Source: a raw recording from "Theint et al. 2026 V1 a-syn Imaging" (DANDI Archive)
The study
Lewy body dementias involve alpha-synuclein aggregates in cortical neurons and impaired visual perception. Thy1-jRGECO1a mice were injected in primary visual cortex (V1) with alpha-synuclein pre-formed fibrils, which seed aggregates, or a control solution, and imaged awake through a cranial window over the following months.

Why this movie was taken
It is one of many recordings of spontaneous and visually evoked activity, not chosen for what it shows, so it may be uneventful. Awake, head-fixed mouse, upper layers of V1, 5 months after injection; the file does not say which injection. Gratings drifting in one of 8 directions were shown to the opposite eye for 1 s, with 3 s of gray screen between; onset times and directions are unknown. Left: jRGECO1a fluorescence (brighter when neurons and processes fire; aggregates are not reported), fixed contrast. Right: same field, dF/F against each pixel's 30th percentile in this clip, black 0% to white +60%, smoothed; faint flickering grain is photon noise. The clip is a 59.6 s excerpt, 150 frames, each averaging 4 raw frames taken at 10 Hz (0.4 s per frame), so fast events are blurred. Frames were rigidly aligned; motion in depth and bleaching are uncorrected. Pixels 1.1 µm; orientation may be rotated or mirrored.

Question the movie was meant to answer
What activity, if any, do neurons and processes in this field show during grating presentation, where and when, and does cortical alpha-synuclein pathology affect such activity?

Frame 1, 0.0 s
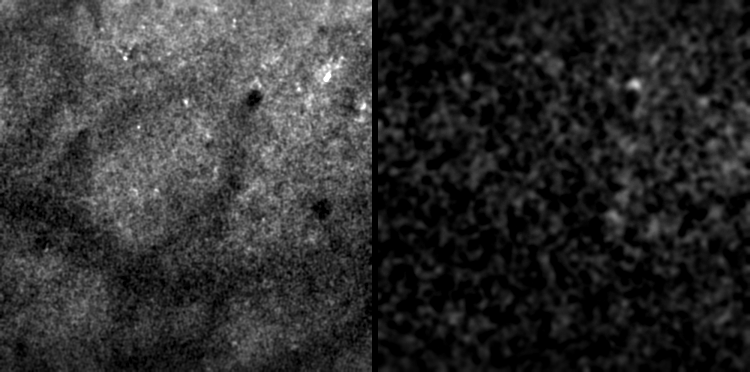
This field is superficial visual cortex, mostly neuropil: a felt of dendrites, axons and synapses whose jRGECO1a brightens when spikes or synaptic input let calcium in. Few cell bodies can be made out, so the plane probably lies in layer 1 or high in layer 2/3, where apical dendrites of deeper pyramidal cells meet local and long-range axons. Small bright puncta could be boutons or cross-cut processes, but jRGECO1a also collects in lysosomes in these mice (PMC6181368), where it barely reports calcium (PMC4846379), so many may be inert. Blood vessels contain no indicator; the broad dark bands are probably shadows of surface vessels, and the compact dark spots vessels cut across.

In healthy V1, a drifting grating drives neurons tuned to its direction, and the summed input can lift the neuropil as a whole. The experiment asks whether seeded alpha-synuclein aggregates, known to accumulate in neurons and affect synapses, alter that drive. Neither the injection nor the stimulus timing is known here.

At this moment the network is near baseline. Most of the tissue shows only photon noise, with faint patches of raised calcium in the neuropil between vessels. The strongest spot borders a compact dark profile, so it could be an active process or slight tissue movement at a vessel edge.

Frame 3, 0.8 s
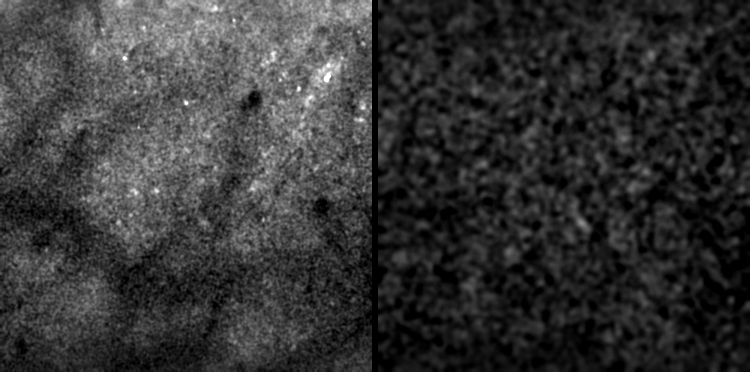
The network stays near baseline, with no new calcium rise that stands clear of the noise. The spot beside the compact dark vessel profile has lost over half its brightness by 0.4 s and most of the rest by 0.8 s. That pace does not rule out firing: neurons of Thy1-jRGECO1a mice lose half their signal in 0.11 to 0.18 s after a grating response (PMC6181368), and virally labelled ones in 0.39 s (PMC4846379). However, the vessel profile was also darker than usual at 0.0 s, so slight displacement at the vessel edge remains as likely as a brief transient in a neighbouring process.

The neuropil dips as a whole at 0.4 s and recovers by 0.8 s, faintly and without favouring any patch. A small swing in shared synaptic input could do this, and so could a change in blood absorbing light above the plane. The tissue's fine structure keeps its place and sharpness within the noise, so a depth shift has no clear support. Nothing here looks like a grating response. Because the stimulus timing is unknown, this quiet may simply be a gray-screen period and says nothing yet about pathology.

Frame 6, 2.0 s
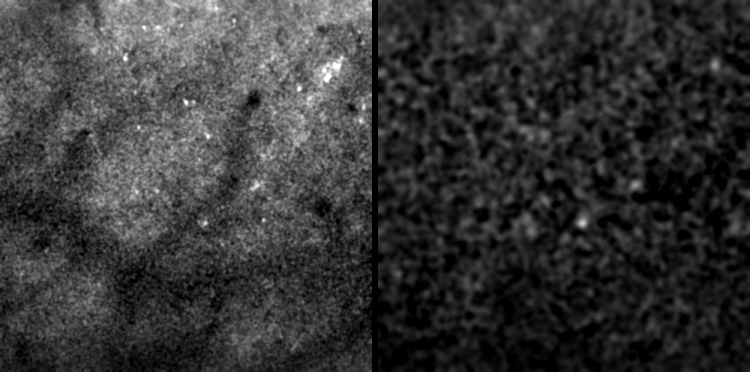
Calcium stays near baseline across most of the neuropil, but one small process is now a candidate for real activity. A punctum in the central neuropil, already faint at 0.8 s, is bright at 1.6 s and brightest at 2.0 s. A rise kept up over 1.2 s is far longer than one brief jRGECO1a transient, and would fit a bouton or a cross-cut dendrite taking in calcium through repeated spikes or local input. The surrounding tissue keeps its place and sharpness within the noise, so a shift that carried the punctum into focus is less likely than activity. Confidence is moderate from one event.

The neuropil as a whole lifts by several percent at 1.2 to 1.6 s and falls back by 2.4 s. The bright neuropil gains most and the dark vessel-shadowed tissue least, as a signal carried by the indicator should, so weak shared input could explain it, although a change in blood absorption would scale the same way. A spot at 1.6 s beside another small dark profile is faint at 1.2 s and gone by 2.0 s, compatible with a brief transient but unproven. No clear grating response is visible.

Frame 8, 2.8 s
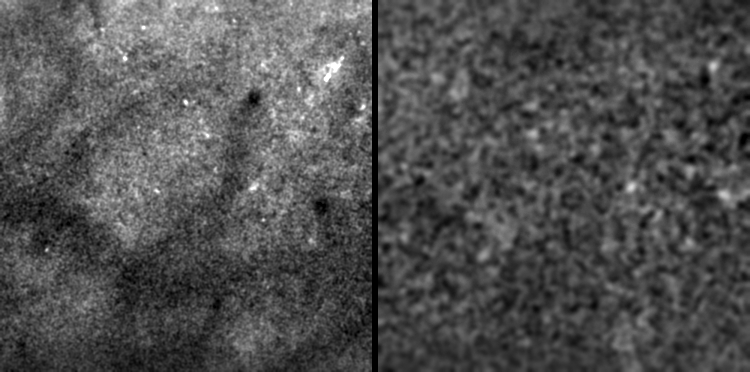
The whole field brightens at once at 2.8 s, after a dip at 2.4 s, in the largest swing so far. Broad synaptic drive could raise calcium in many axons and dendrites together, but should add most light where there is most indicator. Here dark, vessel-shadowed tissue gains about three quarters as many counts as the brightest neuropil, a larger percentage rise. Much of the lift therefore looks like light added evenly over the image, as a screen leaking into the detector would give, with a smaller part that scales with the tissue and may be calcium. A depth shift is a weaker candidate, because the puncta stay about as sharp as before and vessel profiles keep their usual contrast. How briefly the lift lasts will not settle its source, since jRGECO1a can lose half its signal within 0.2 s in these mice (PMC6181368).

The candidate punctum weakens at 2.4 s and is lost in the noise by 2.8 s, which fits calcium being cleared after its rise. Two other spots are now brightest, one in the central-right neuropil beside a vessel-shadow band and one near a vessel. Single frames cannot show whether they fired.

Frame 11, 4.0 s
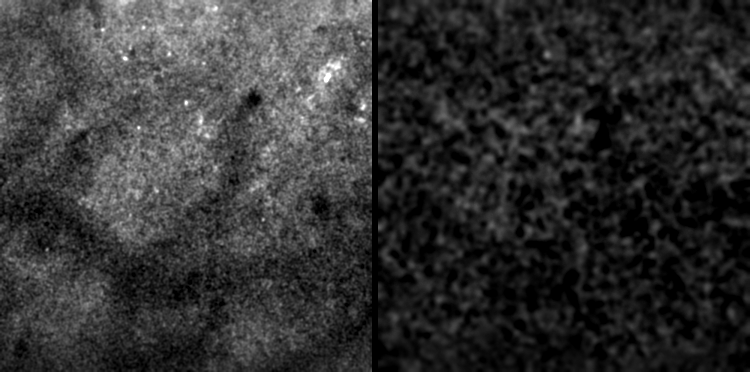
One structure near the upper-left edge takes in calcium at 3.2 s, stays raised at 3.6 s and is silent by 4.0 s. Two frames at the same site fit a brief burst reported by jRGECO1a, probably in a soma or a thick process.

The field gives up its lift within 0.8 s. It is still partly raised at 3.2 s, falls by 3.6 s and stays low at 4.0 s. What remains at 3.2 s is spread almost evenly over dark and bright tissue, so it again resembles added light more than calcium. Together the two raised frames span about the length of one grating, but a single event cannot show that the screen caused it. The tissue does not move with the brightness: the bright cluster was equally elongated in the 2.4 s dip and at 3.2 s.

The strongest spots at 2.8 s are gone by 3.2 s. That is fast but not impossible for jRGECO1a in these mice, so they remain unresolved. A small bright spot at 4.0 s appears in one frame only. No grating response can be assigned to any neuron yet.

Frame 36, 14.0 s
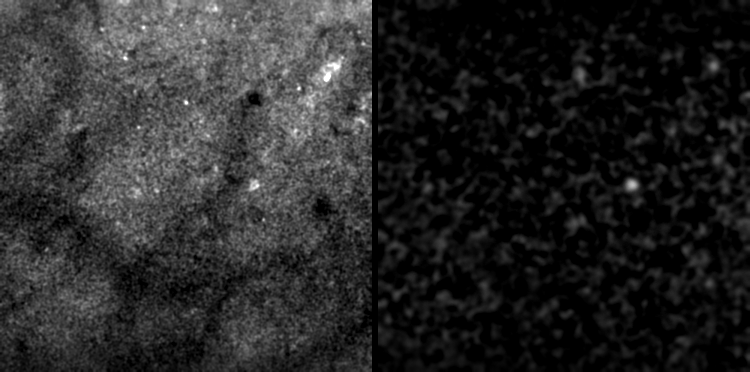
Separate neurons now take in calcium at different times. First, a small structure in the dim lower-right tissue is bright at 4.8 s and fades through 5.2 and 5.6 s, while another beside a small vessel profile on the left peaks at 5.2 s and fades over about a second. Both clear as jRGECO1a should after a burst. The whole field then lifts at 6.4 to 6.8 s, about one stimulus cycle after the 2.8 s lift, so a screen-linked cause becomes more plausible.

A structure in the central-right neuropil, beside a vessel-shadow band, gives the best evidence of sustained firing. It rises at 9.6 s, holds strongly from 10.0 to 10.8 s, is weaker at 11.2 s and quiet by 12.0 s. This outlasts the indicator's own decay, so it probably kept spiking for about a second. It is roughly 10 µm across with a dimmer centre in some frames, fitting a small soma with an indicator-poor nucleus.

The same soma lights up again at 13.6 to 14.0 s, while the surrounding neuropil is low, so shared drive is not needed to explain it. The two rises are roughly one cycle apart, but two events cannot establish grating locking or tuning. A broad field rise from 9.6 to 11.2 s is weaker than the earlier lifts.

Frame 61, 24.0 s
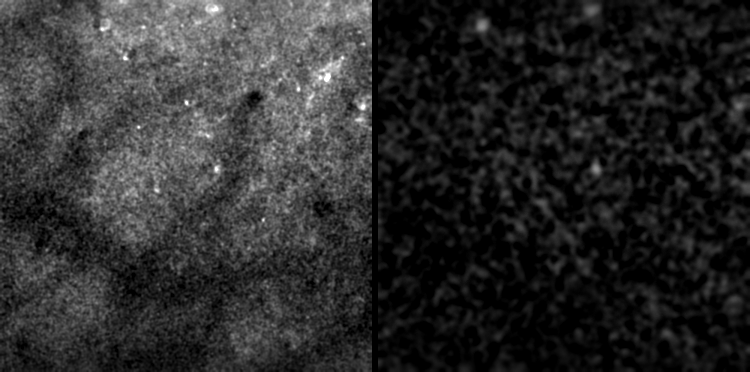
Two neurons take in calcium together, the clearest activity so far. One lies in the central neuropil beside the vessel-shadow band, and the other near the upper-left edge. Both are silent at 22.4 s, bright at 22.8 s, brightest at 23.2 s, weaker at 23.6 s and faint at 24.0 s, falling by half in about half a second as jRGECO1a reports calcium clearing after spike bursts. The upper-left structure forms a ring around a dark centre, as a soma with an indicator-poor nucleus would; the central one, about 9 µm across, is probably a small soma too. A third element, ring-shaped at the top edge, rises at 23.6 s and is still raised at 24.0 s, after an earlier rise at 16.0 s.

The whole field lifts at 14.8, 18.8 and 22.8 to 23.2 s, at the stimulus interval, so the pair's burst began with one of these lifts and may have been visually driven. Movement is an unlikely cause, because the tissue keeps its place. At 20.4 s a right-sided patch of neuropil brightens and mostly fades by 20.8 s, while two small structures within that side stay raised. Local input could do this.

The soma active at 14.0 s stays nearly quiet during the joint burst, so different neurons fire at different times.

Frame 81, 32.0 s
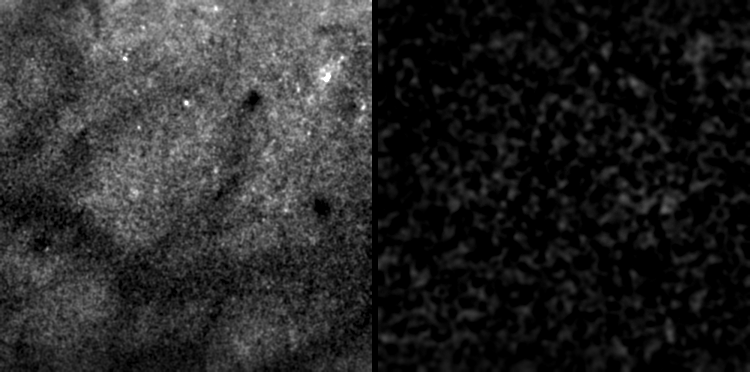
A different group of neurons and processes fires as the earlier pair falls silent. At 25.6 to 26.0 s, two compact structures to the right of the vessel-shadow band take in calcium together, while the neuropil around them also brightens. Both stay bright for two frames, and the lower one has nearly fallen to baseline by 26.4 s, fitting short spike bursts with shared local input. The central-right soma active near 10 and 14 s rises again at 26.8 to 27.6 s.

The pair from 23 s clears its calcium by about 25.2 s. The central neuron is raised again, weakly, from 29.2 to 30.4 s, alongside a second small spot at 30.0 s. Four frames at one site make a few spikes or sustained local input likely.

The whole field lifts most at 26.8 and 30.8 s, again 4 s apart, spanning neuropil and vessel shadows, and is back near baseline within two frames. At 31.2 s the remaining rise is nearly the same number of counts in dark and bright tissue, pointing to stray screen light for that part, although calcium may contribute before it. A small structure near the bright cluster stands out above the lift at 30.8 to 31.2 s. The central neuron's weak rise began before that lift, so it looks spontaneous or driven by something else.

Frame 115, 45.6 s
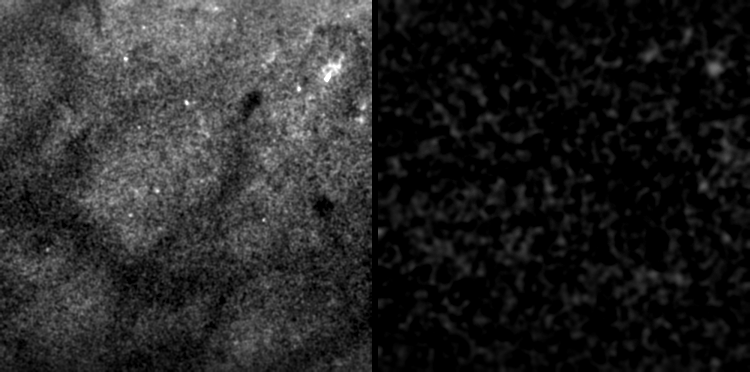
The central-right soma fires its strongest burst at 34.4 s, stays bright at 34.8 s and is fading at 35.2 s, with a punctum on the near side of the shadow band active beside it. At 34.8 s the central neuron and its upper-left partner both rise too, more weakly than near 23 s, so the pair co-fires a second time. The central-right soma is raised again between 38.0 and 40.4 s, and smaller structures light up at 40.8 and 41.2 s. Activity is therefore sparse but spread over several neurons and processes.

The central neuron bursts at 42.8 to 43.2 s, fades at 43.6 s and is near baseline by 44.4 s, as jRGECO1a would report. It lies within about 1 µm of the element active near 23 s, so one neuron is firing repeatedly. The central-right soma joins weakly, mainly at 43.2 s.

The whole field lifts at 34.8, 38.8 and 42.8 s, keeping the 4 s interval, and spans vessel shadows. At 43.2 s the lift is nearly the same in counts across dark and bright tissue, so stray screen light probably supplies much of it. The field then sinks to its lowest levels at 44.8 to 45.2 s. This fall scales with tissue brightness, as lower calcium or more blood above the plane would give. By 45.6 s the neurons are quiet.

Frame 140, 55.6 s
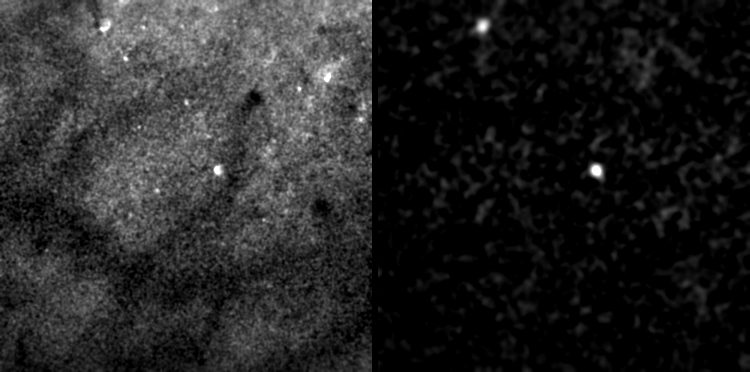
The pair that fired near 23 s takes in calcium together again: the central neuron beside the vessel-shadow band and its upper-left partner. Both are silent at 54.4 s, rise at 54.8 s, peak by 55.2 s and stay bright at 55.6 s, as jRGECO1a would report during spike bursts. The upper-left structure is again a ring around a dark centre, and at 55.2 s thin processes extend from it, so it is almost certainly a soma with proximal dendrites filling with calcium.

Earlier, the central neuron rises weakly at 46.8 to 47.6 s, outlasting the field-wide lift at 46.8 s. A small structure beside the left vessel profile is active at 50.0 to 50.4 s, and the punctum beside the shadow band at 50.8 to 51.6 s.

The field lifts at 46.8, 50.8 and 54.8 s, still 4 s apart. The last lift has fallen by 55.6 s while both neurons stay bright, so their calcium rise is not the field-wide light itself.

The pair has now co-fired near 23, 35 and 55 s, about three and five stimulus cycles apart. A preferred direction shown in shuffled order could produce that, and so could a shared input that comes and goes. An effect of pathology cannot be judged from this clip alone.

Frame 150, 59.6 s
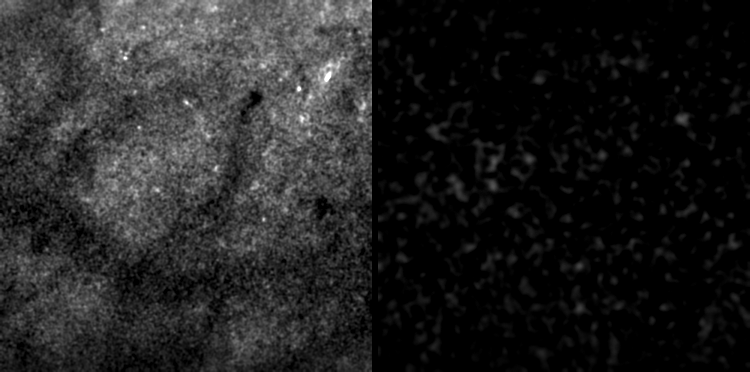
The central neuron clears its calcium, then fires again with only one clear frame of elongation and without its upper-left partner. Both are still raised at 56.0 s; by 56.4 s the partner is lost and the central one fading, and by 57.2 s it is near baseline. It is bright again at 58.4 to 58.8 s, fading at 59.2 s and quiet by 59.6 s. At 58.4 s the signal is elongated, as if a short stretch of process were included. The two neurons therefore sometimes co-fire but are not locked together.

Before that, at 57.6 to 58.0 s, neuropil and several small structures on the right brighten together, the strongest at the tissue near the right edge. This patchy rise is probably local synaptic input and spiking. A field-wide lift then peaks at 58.4 to 58.8 s, 4 s after the last one, and is gone by 59.2 s. The faint ring across the shadow band lies at the site of the central-right soma and is probably the same neuron, weakly active.

The central neuron's repeat starts about one stimulus cycle after its previous burst. If gratings drove both, it is probably not narrowly tuned; spontaneous firing fits too. The clip shows sparse, recurring activity, but cannot reveal an effect of pathology.

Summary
This patch of superficial V1 is mostly neuropil, with a few small neurons that fire sparsely. When they spike, calcium enters and jRGECO1a brightens, then fades over roughly a second. A central neuron, about 9 µm across, is strongly raised at 22.8–23.6, 42.8–43.2, 54.8–55.6 and 58.4–58.8 s, and weakly near 29.2–30.4, 34.8 and 47.2–47.6 s. An upper-left soma, ring-shaped with visible processes, co-fires with it near 23, 35 and 55 s, and rises alone near 3.4 s. A central-right soma beside the vessel-shadow band fires near 10.0–10.8, 13.6–14.4, 27.2, 34.4–35.2 (its strongest) and 38–40 s. Others fire once or twice, including pairs near 5 and 25.6–26.0 s.

The whole field also lifts every 4 s: near 2.8, 6.8, 14.8, 18.8 and so on to 58.8 s, with only a broad, weak rise near 10.8 s. The tissue keeps its place and sharpness during lifts, so movement probably explains little of them.

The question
The movie answers the first part partly and the pathology part not at all. The 4 s rhythm matches the stimulus cycle and is absent from a black-screen clip of the same mouse. A window of about 1 s, the length of a grating, is raised in all 15 cycles by a similar 5 to 6 counts in dark and bright tissue, which is what stray screen light would give. A smaller part scales with the tissue and may be neuropil calcium. In another mouse viewing gratings, by contrast, a rise locked to the cycle scales with tissue brightness, as a neuropil response should.

All four strong rises of the central neuron begin with a lift and several outlast it, which makes grating-driven firing plausible in that neuron. Its weak rise at 29.2 s, and the central-right soma's at 9.6 and 13.6 s, begin before the expected lift and look more spontaneous. Without onsets, directions, the injection or a matched comparison, neither tuning nor a pathology effect can be judged.

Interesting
1. The central neuron responds strongly on only some cycles, including two in a row (54.8 and 58.4 s). It may be broadly tuned, or gated by arousal. Moderately sure that it is selective for cycles, unsure why. Test: align many trials to direction, running and pupil size.

2. The upper-left partner joins near 23, 35 and 55 s, three and five cycles apart, but not at 42.8 or 58.4 s. The two may share some input or a preferred direction. Low to moderate confidence from three events. Test: compare their tuning and their trial-to-trial correlations, including on gray screen.

3. The lift also enters vessel lumens, which hold no indicator: the two least clipped gain about 4 counts. Its brevity is no argument against calcium, since Thy1-jRGECO1a neurons lose half their signal in 0.11–0.18 s (PMC6181368). About 2 s after the window opens, the signal that scales with tissue dips by roughly 5%. Gratings dim even calcium-insensitive GFP, probably through blood absorption (PMC12119086), so vessel dilation is a candidate. Fairly sure that much of the lift is stray light, unsure of the remainder. Test: record with the laser off and the screen on, shield the objective, and add an inert second label.

